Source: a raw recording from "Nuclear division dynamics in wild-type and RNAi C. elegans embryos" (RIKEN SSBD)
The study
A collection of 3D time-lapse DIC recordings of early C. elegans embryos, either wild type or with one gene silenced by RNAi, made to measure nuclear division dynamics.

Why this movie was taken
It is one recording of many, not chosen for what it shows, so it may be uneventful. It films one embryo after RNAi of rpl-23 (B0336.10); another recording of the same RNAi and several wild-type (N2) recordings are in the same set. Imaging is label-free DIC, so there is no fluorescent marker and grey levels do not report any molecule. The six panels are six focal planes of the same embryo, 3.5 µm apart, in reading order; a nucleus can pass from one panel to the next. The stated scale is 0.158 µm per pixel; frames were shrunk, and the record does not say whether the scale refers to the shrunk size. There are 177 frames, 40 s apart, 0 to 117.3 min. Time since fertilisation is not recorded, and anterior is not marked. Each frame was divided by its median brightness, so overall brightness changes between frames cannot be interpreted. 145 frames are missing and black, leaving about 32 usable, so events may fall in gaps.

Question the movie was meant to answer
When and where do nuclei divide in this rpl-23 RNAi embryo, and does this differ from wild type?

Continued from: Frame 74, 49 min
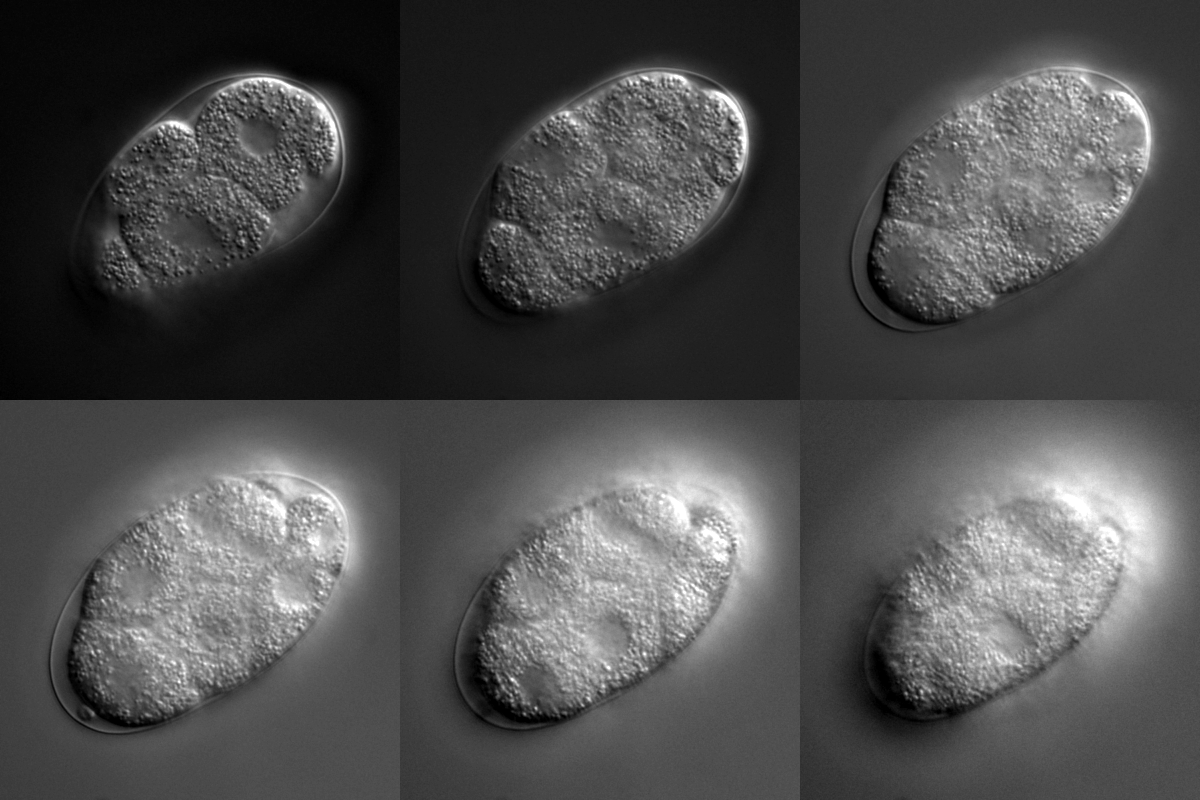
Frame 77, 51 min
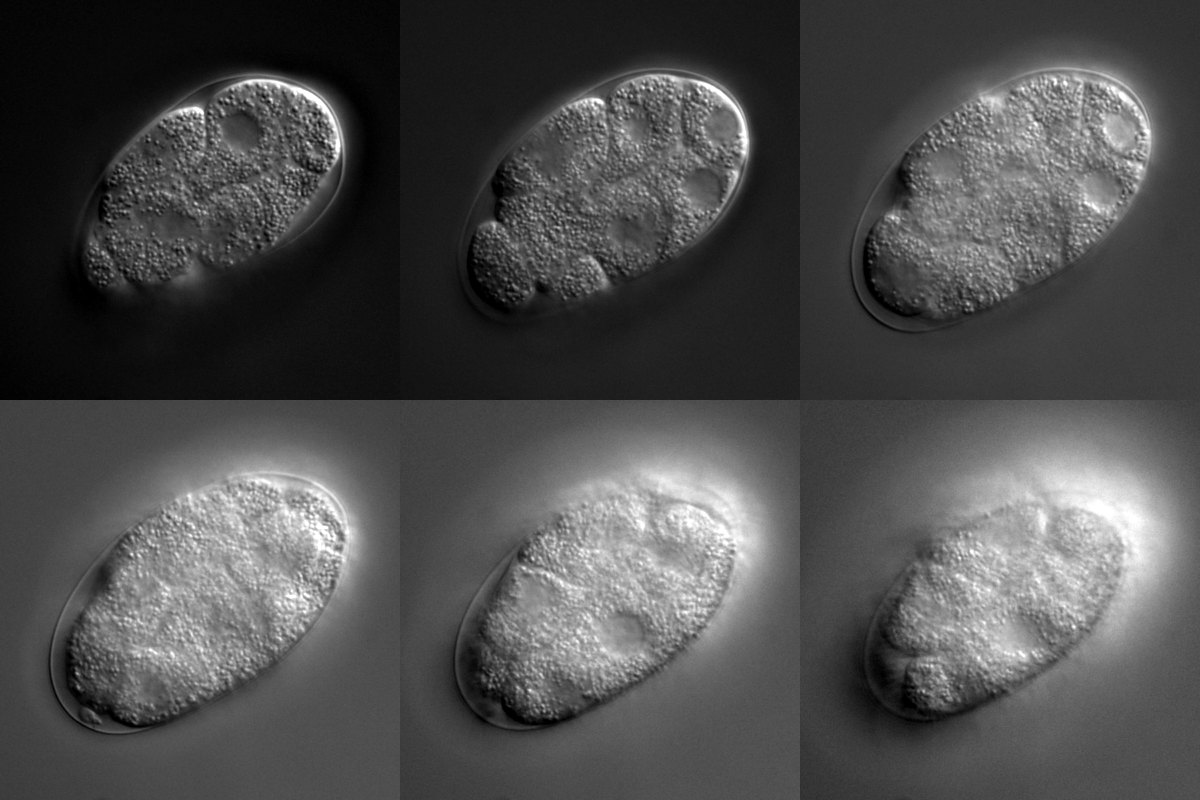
The AB granddaughters have moved from spindle stages into cytokinesis, taking the embryo from eight cells toward twelve. ABpl shows it best: a new ventral cleft in the shallow planes separates two granule-poor centres, probably its re-forming daughter nuclei. Deep in the embryo, a cleft has opened on the dorsal surface beside a clear area that now reaches under the posterior end. This is probably ABpr dividing, and it supports the earlier reading of an elongating spindle. New indentations at the anterior end, one shallow and one deep, suggest that ABal and ABar are also furrowing, though their daughters are hard to assign and abscission cannot be judged.

P3 and, less so, E have risen to shallower planes, reversing P3's earlier descent; ABpr's posterior daughter probably pushed them up from below within the rigid eggshell. MS, E, C and P3 keep round nuclei, those of E and P3 now crisper as interphase proceeds.

*rpl-23* RNAi has therefore not stopped spindle elongation or furrowing in this third AB round.

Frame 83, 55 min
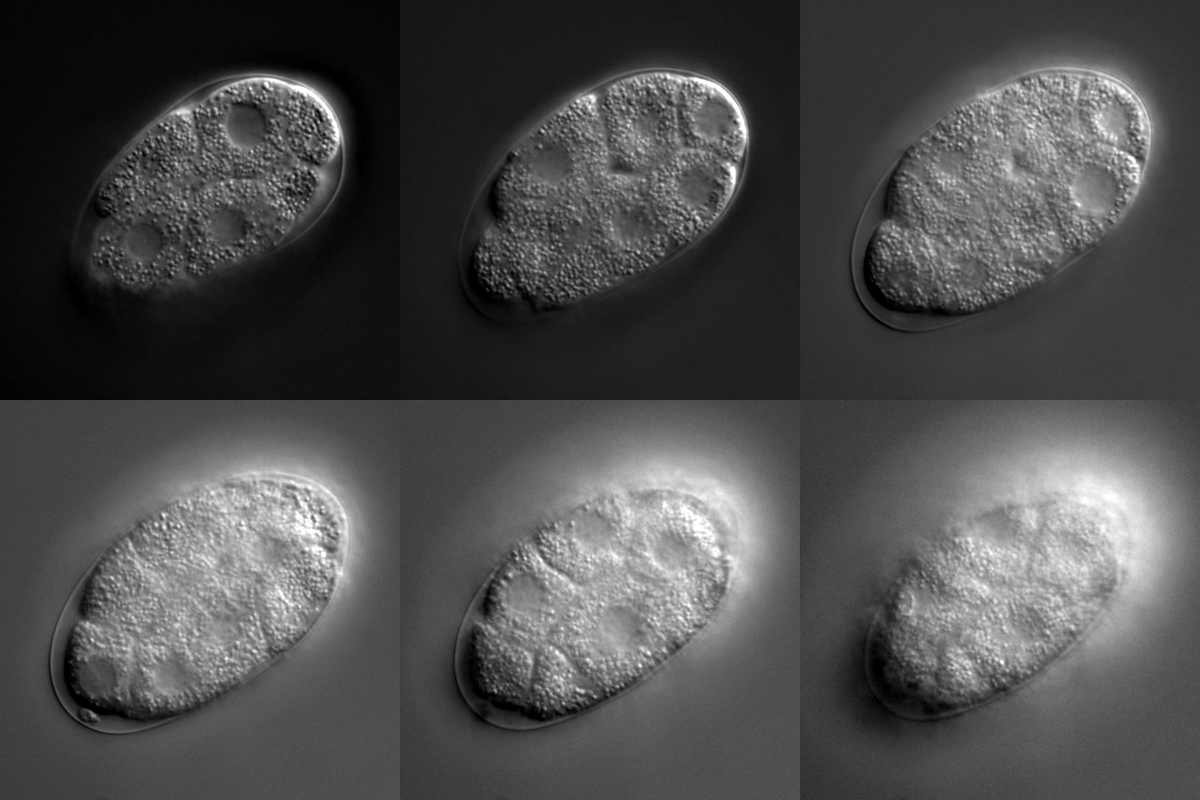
The AB lineage has finished its third round of division and returned to interphase, giving an embryo of probably 12 cells: eight AB descendants plus MS, E, C and P3. Both ABpl daughters now have large, round nuclei on the ventral side, as expected when re-formed envelopes import protein and expand. The deep ABpr pair also has two clear nuclei. Four more nuclei in the anterior half, at different depths, are probably the ABal and ABar daughters, though I cannot pair them securely. This supports the furrows read at 51 min.

The surface clefts are closing as the daughters flatten together: ABpl's by 53 min, the deep dorsal one by 55 min. Cortical relaxation and spreading adhesion probably do this.

MS may be next to divide. Its nucleus was still crisp at 53 min but is blurred at 55 min, possibly starting envelope breakdown, although a focal shift could look similar. E's nucleus is large and sharply bounded, and C and P3 remain in interphase. MS slightly ahead of E would match wild type, so *rpl-23* RNAi still shows no obvious change in order.

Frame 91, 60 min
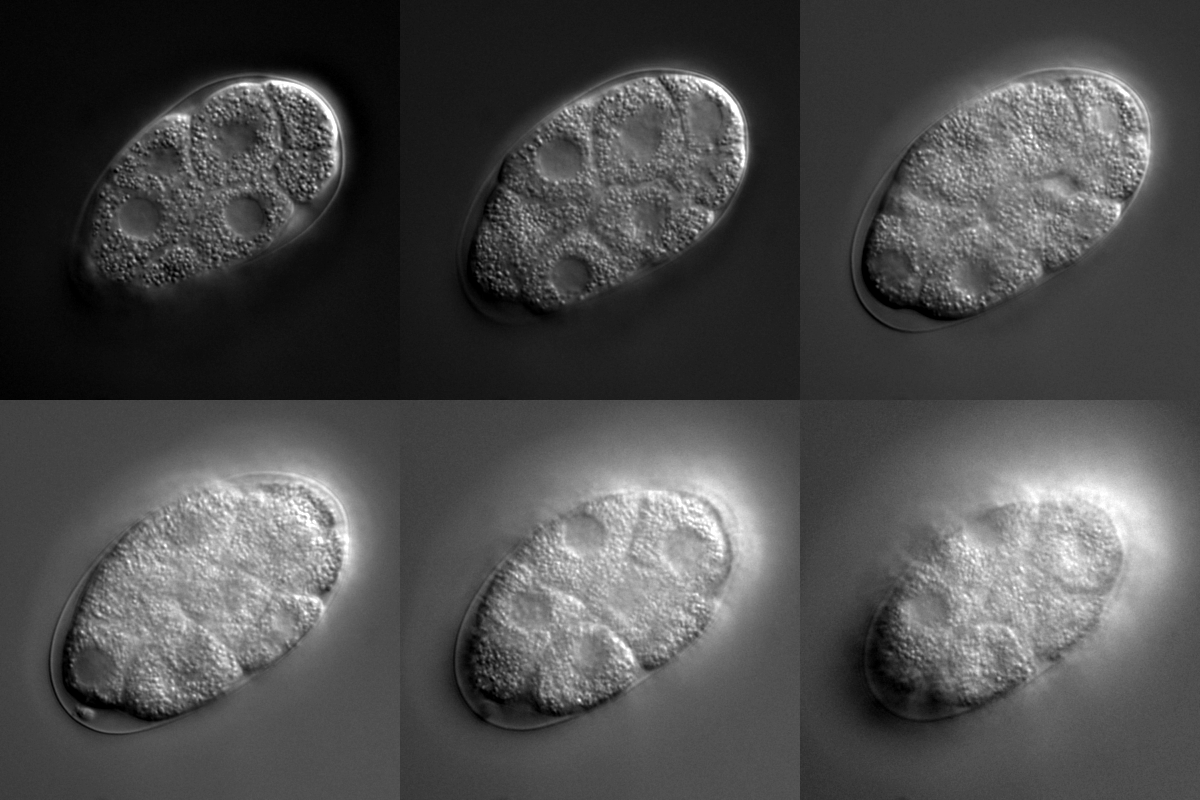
MS has divided and E is following, while C appears to be entering mitosis: the non-AB founder cells are dividing in sequence. MS's deep ventral nucleus is gone by 57 min, so its blur at 55 min was probably envelope breakdown rather than a focal shift. At 60 min fresh boundaries and a deep ventral cleft enclose a granule-poor cell further anterior, probably MSa; MSp is harder to assign.

E's nucleus is swollen and vague at 57 min and gone by 60. Clear areas now lie shallower and deeper in the posterior ventral region, suggesting anaphase or early cytokinesis, though one could be MSp. C's nucleus enlarges, then loses its crisp edge, while P3 remains in interphase.

All eight AB descendants keep nuclei. One anterior ventral nucleus rises toward the shallow side, its cell probably pushed up by MS dividing beneath. The MS–E–C order matches wild type, so *rpl-23* RNAi has not disrupted these lineage-specific clocks' sequence.

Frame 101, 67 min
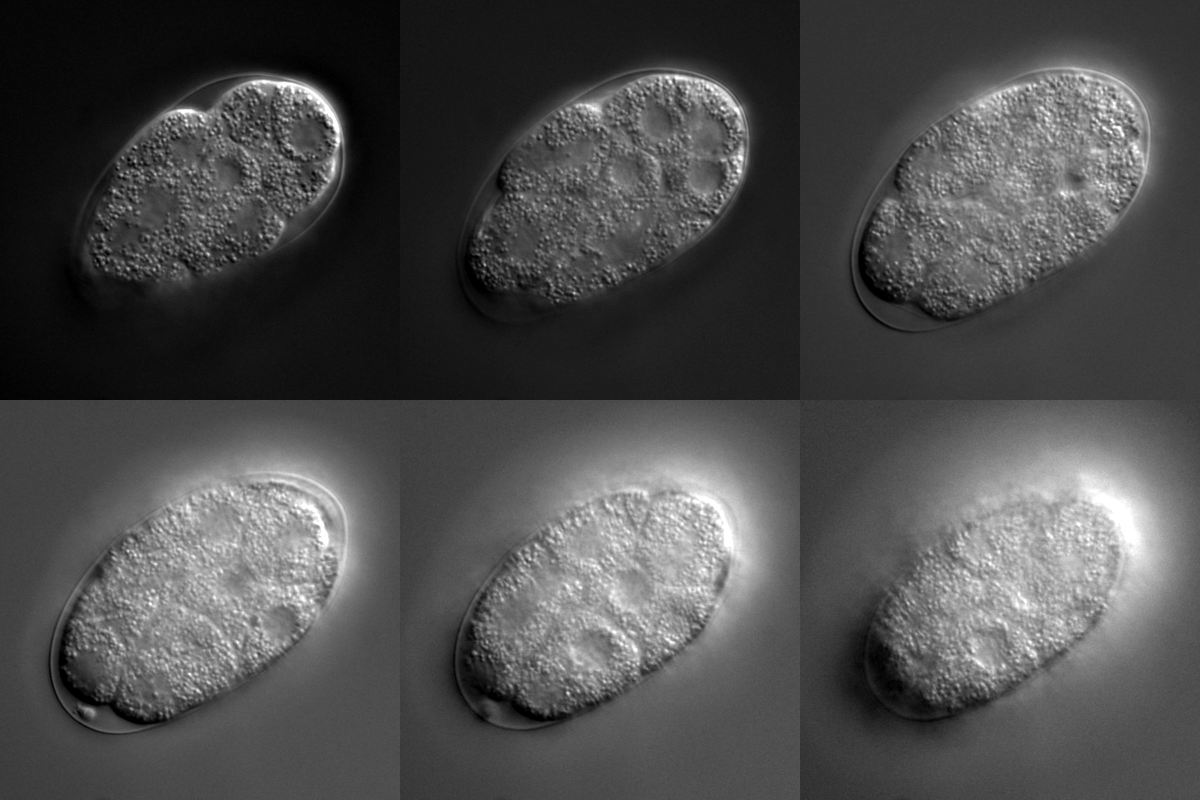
The eight AB descendants have entered their fourth mitosis, while the younger founder daughters have moved into interphase. The large, sharply bounded AB nuclei along the shallow face, at the anterior end and on the deep dorsal side, still intact at 61 min, have all given way to vague or elongated granule-poor areas, as expected after envelope breakdown and spindle assembly. Deeper dorsal and anterior clefts fit mitotic rounding, though some could be early furrows.

C has probably divided: smaller round nuclei replace its single large one in the shallow posterior region, but Ca, Cp, P3 and a possible E daughter are hard to tell apart there. The deep ventral nucleus, probably MSa's, is now crisp, and others have appeared nearer the middle and posterior ventral side, consistent with MS and E daughters re-forming nuclei. The embryo has probably about 15 cells.

AB envelope breakdowns are now 12–22 min apart. Comparable mitotic stages in wild-type recordings from the same set are about 16–17 min apart, so no clear slowing shows. *rpl-23* RNAi still permits AB synchrony and lineage-specific cycling.

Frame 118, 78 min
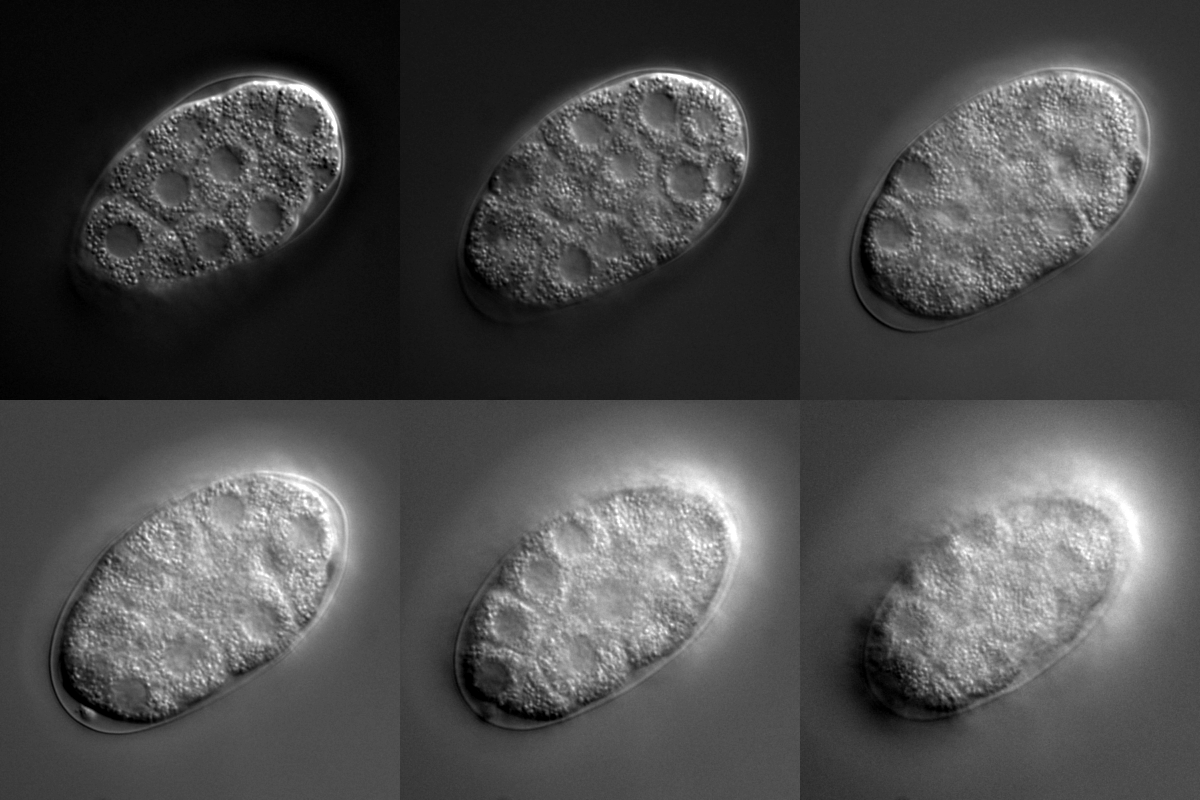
The AB lineage has completed its fourth division and returned to interphase. Small round nuclei had already re-formed across the shallow and deep planes by 70 min, so most AB cells went from spindles through furrowing within about 3 min. By 78 min these nuclei are larger and sharply bounded, tiling the shallow face and following the anterior–dorsal edge in a row of four, as expected of growth through interphase. There are probably 16 AB cells, though they cannot all be counted securely. The dorsal and anterior clefts have closed, probably as rounded cells relaxed and spread their contacts. Cleavage without growth has divided the same cytoplasm into smaller cells.

MSa's large deep nucleus, still crisp at 70 min, is now vague. It may have entered mitosis or divided, but displacement is also possible. A small cell now wedged at the posterior end could be a P3 daughter (P4 or D), though no division was seen.

Wild type has about 24 cells at this AB stage, and E cells ingress soon after. Here a probable E-daughter nucleus still lies near the posterior ventral surface, about 5 µm deep at 70 min and 7 µm at 78 min, so internalisation has hardly begun. *rpl-23* RNAi has not stopped the fourth AB round.

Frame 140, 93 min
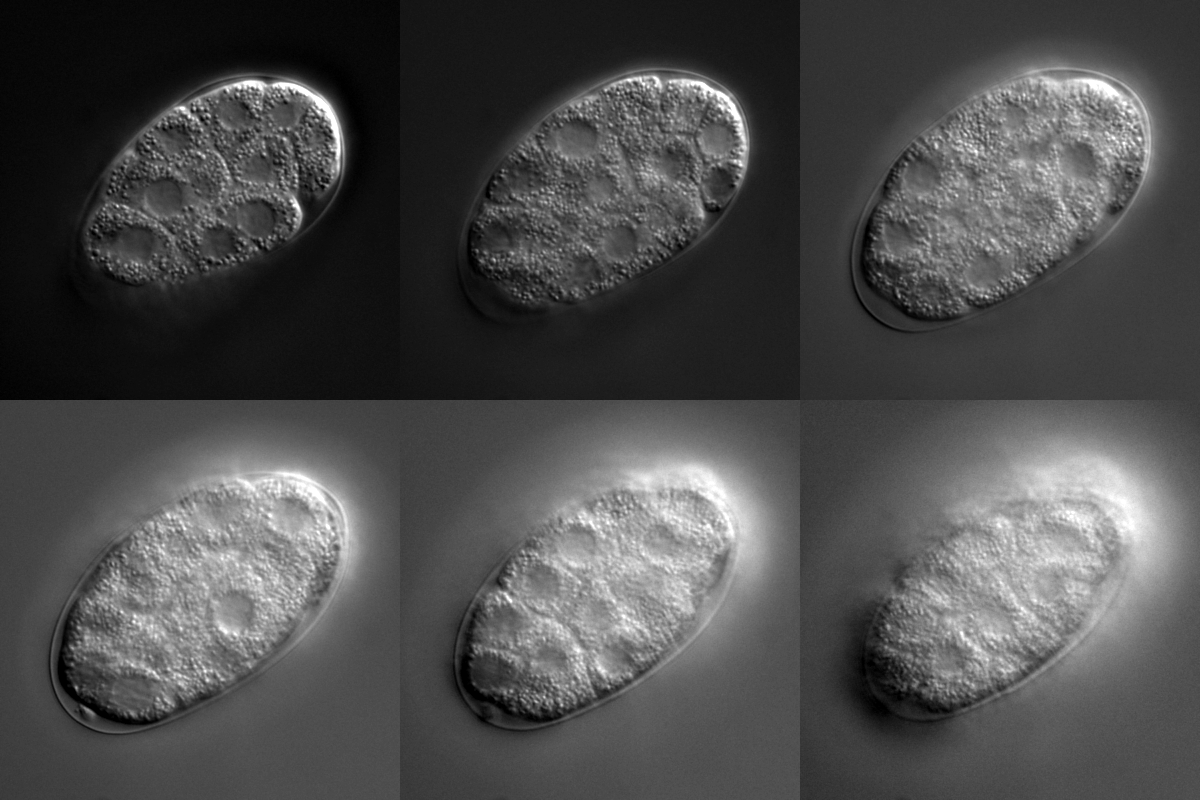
The AB cells now appear to be entering their fifth mitosis. The shallow-face nuclei enlarged in place by 84 min, keeping the number and arrangement of 78 min, and at 93 min several are wider and less sharply bounded; two anterior clear zones, one shallow and one deep, are now oval. This fits late prophase or envelope breakdown rather than a missed division, which should leave more, smaller nuclei. The cycle has thus lasted about 26–32 min, against 12–22 before. It also lengthens in the wild-type recordings, to about 22–25 min, so most of this is normal; in wild type the extra time goes into interphase (PMC4309120).

New nuclei and a cleft on the anterior ventral side suggest that MSa, and perhaps MSp, divided.

A probable E daughter is ingressing. Its large nucleus moves from about 7 µm below the ventral surface at 78 min to 9 µm at 84 and 10 µm at 93 min, staying crisp throughout. A second large interior nucleus toward the posterior may be its sister's. A pocket has also opened at the posterior ventral surface. In wild type Ea and Ep internalise from the 26-cell stage by myosin-driven apical constriction (PMC10081768); DIC shows the inward movement, not the force, and does not prove the cells' identity.

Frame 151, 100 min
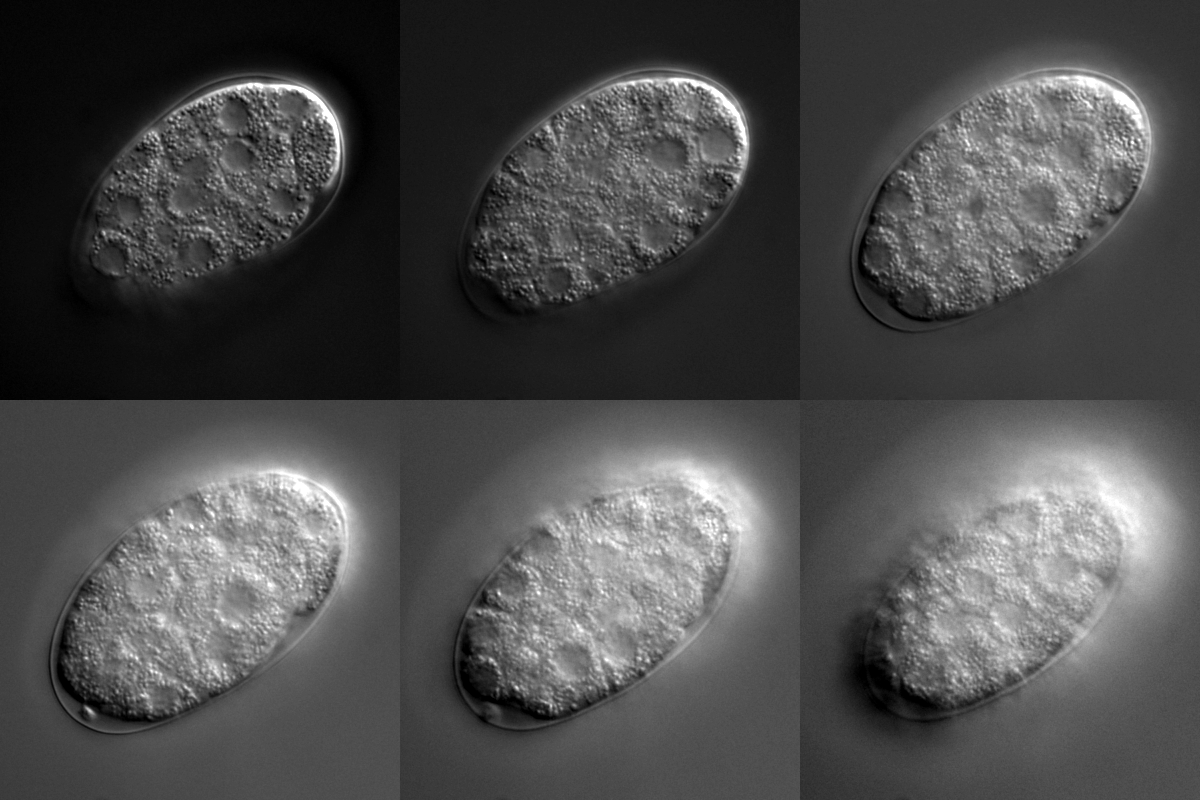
Most AB cells have probably completed their fifth division, unseen between 93 and 100 min, and re-formed interphase nuclei. The broad, soft-edged nuclei of the shallow face have been replaced by rounder, distinctly smaller ones in new positions, including several toward the anterior end. Deep along the anterior–dorsal edge, small nuclei now sit just under the surface between notches, as expected of newly separated daughters. This supports reading 93 min as mitotic entry. Full synchrony and 32 AB cells cannot be confirmed, but *rpl-23* RNAi has not evidently prevented this round.

Two large interior nuclei, probably Ea's and Ep's, have stayed in interphase while the AB cells divided around them. The anterior one has sunk little further, to about 11 µm below the ventral surface, so it is essentially internalised; the other lies behind it and shallower. The shallow posterior–ventral cleft has closed and a deeper one has opened. In wild type Ea and Ep delay division as they ingress, with a cycle of about 40–42 min against 22–24 min for MS daughters (PMC4152275), which fits these lingering nuclei. The cells' identity remains unproven.

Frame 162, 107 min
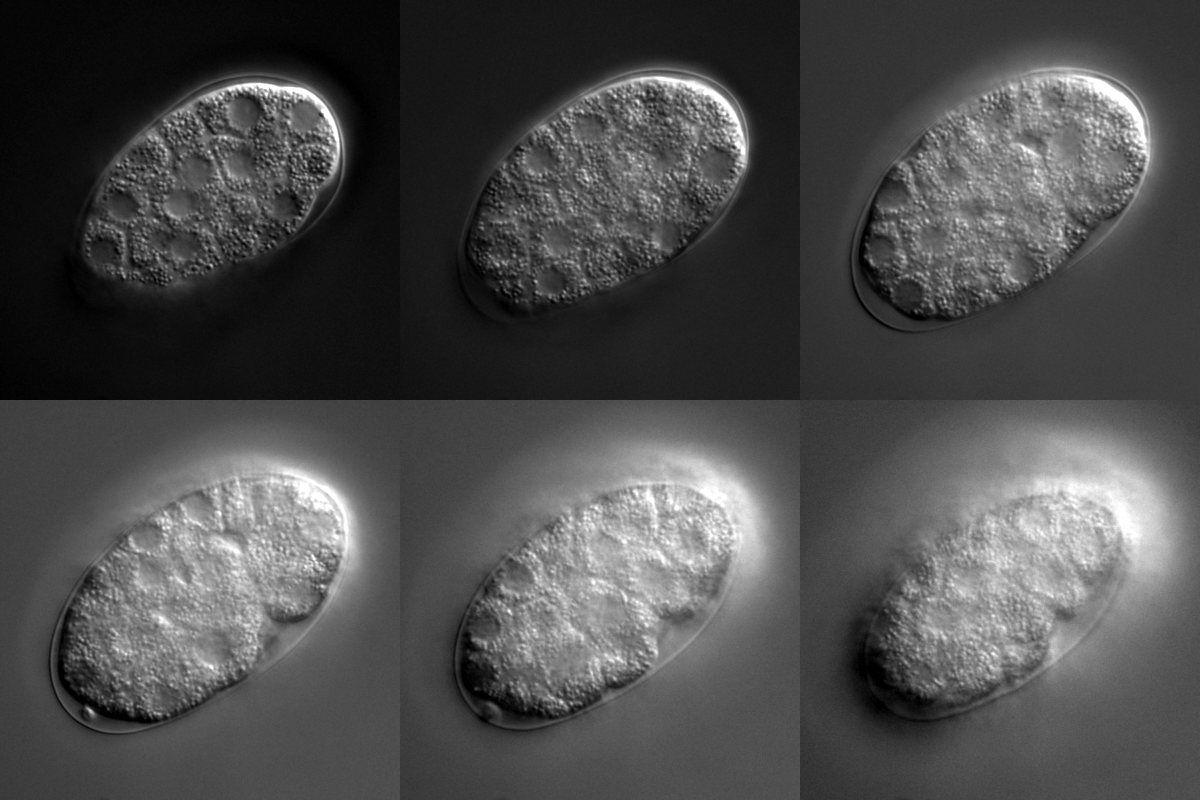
The probable E daughters have entered mitosis inside the embryo while the AB descendants rest in interphase. Both large interior nuclei were round and crisp at 103 min; the anterior one was irregular at 105 min, and both had lost their clear outlines by 107 min, when bright boundaries cross that region. Loss in two neighbouring cells at once fits envelope breakdown better than displacement. E divided at about 57–60 min, so this cycle lasted roughly 45–50 min, far longer than any AB cycle here and close to the 40–42 min known for wild-type Ea and Ep (PMC4152275). That supports their identity as Ea and Ep.

Across the shallow face the small AB nuclei are rounder, crisper and more numerous in focus, as expected when newly formed nuclei grow. The notches along the deep anterior–dorsal edge have smoothed over sharply bounded nuclei, probably as daughters relaxed and adhered. Both support a fifth AB division completed by about 100 min.

The posterior–ventral cleft has deepened and now spans the deeper planes, with a rounded posterior cell group behind it. A wild-type recording from the same set shows a similar cleft at this stage, so it is probably part of normal gastrulation, although rounding MS or posterior cells may contribute. *rpl-23* RNAi has not evidently stopped late cleavage.

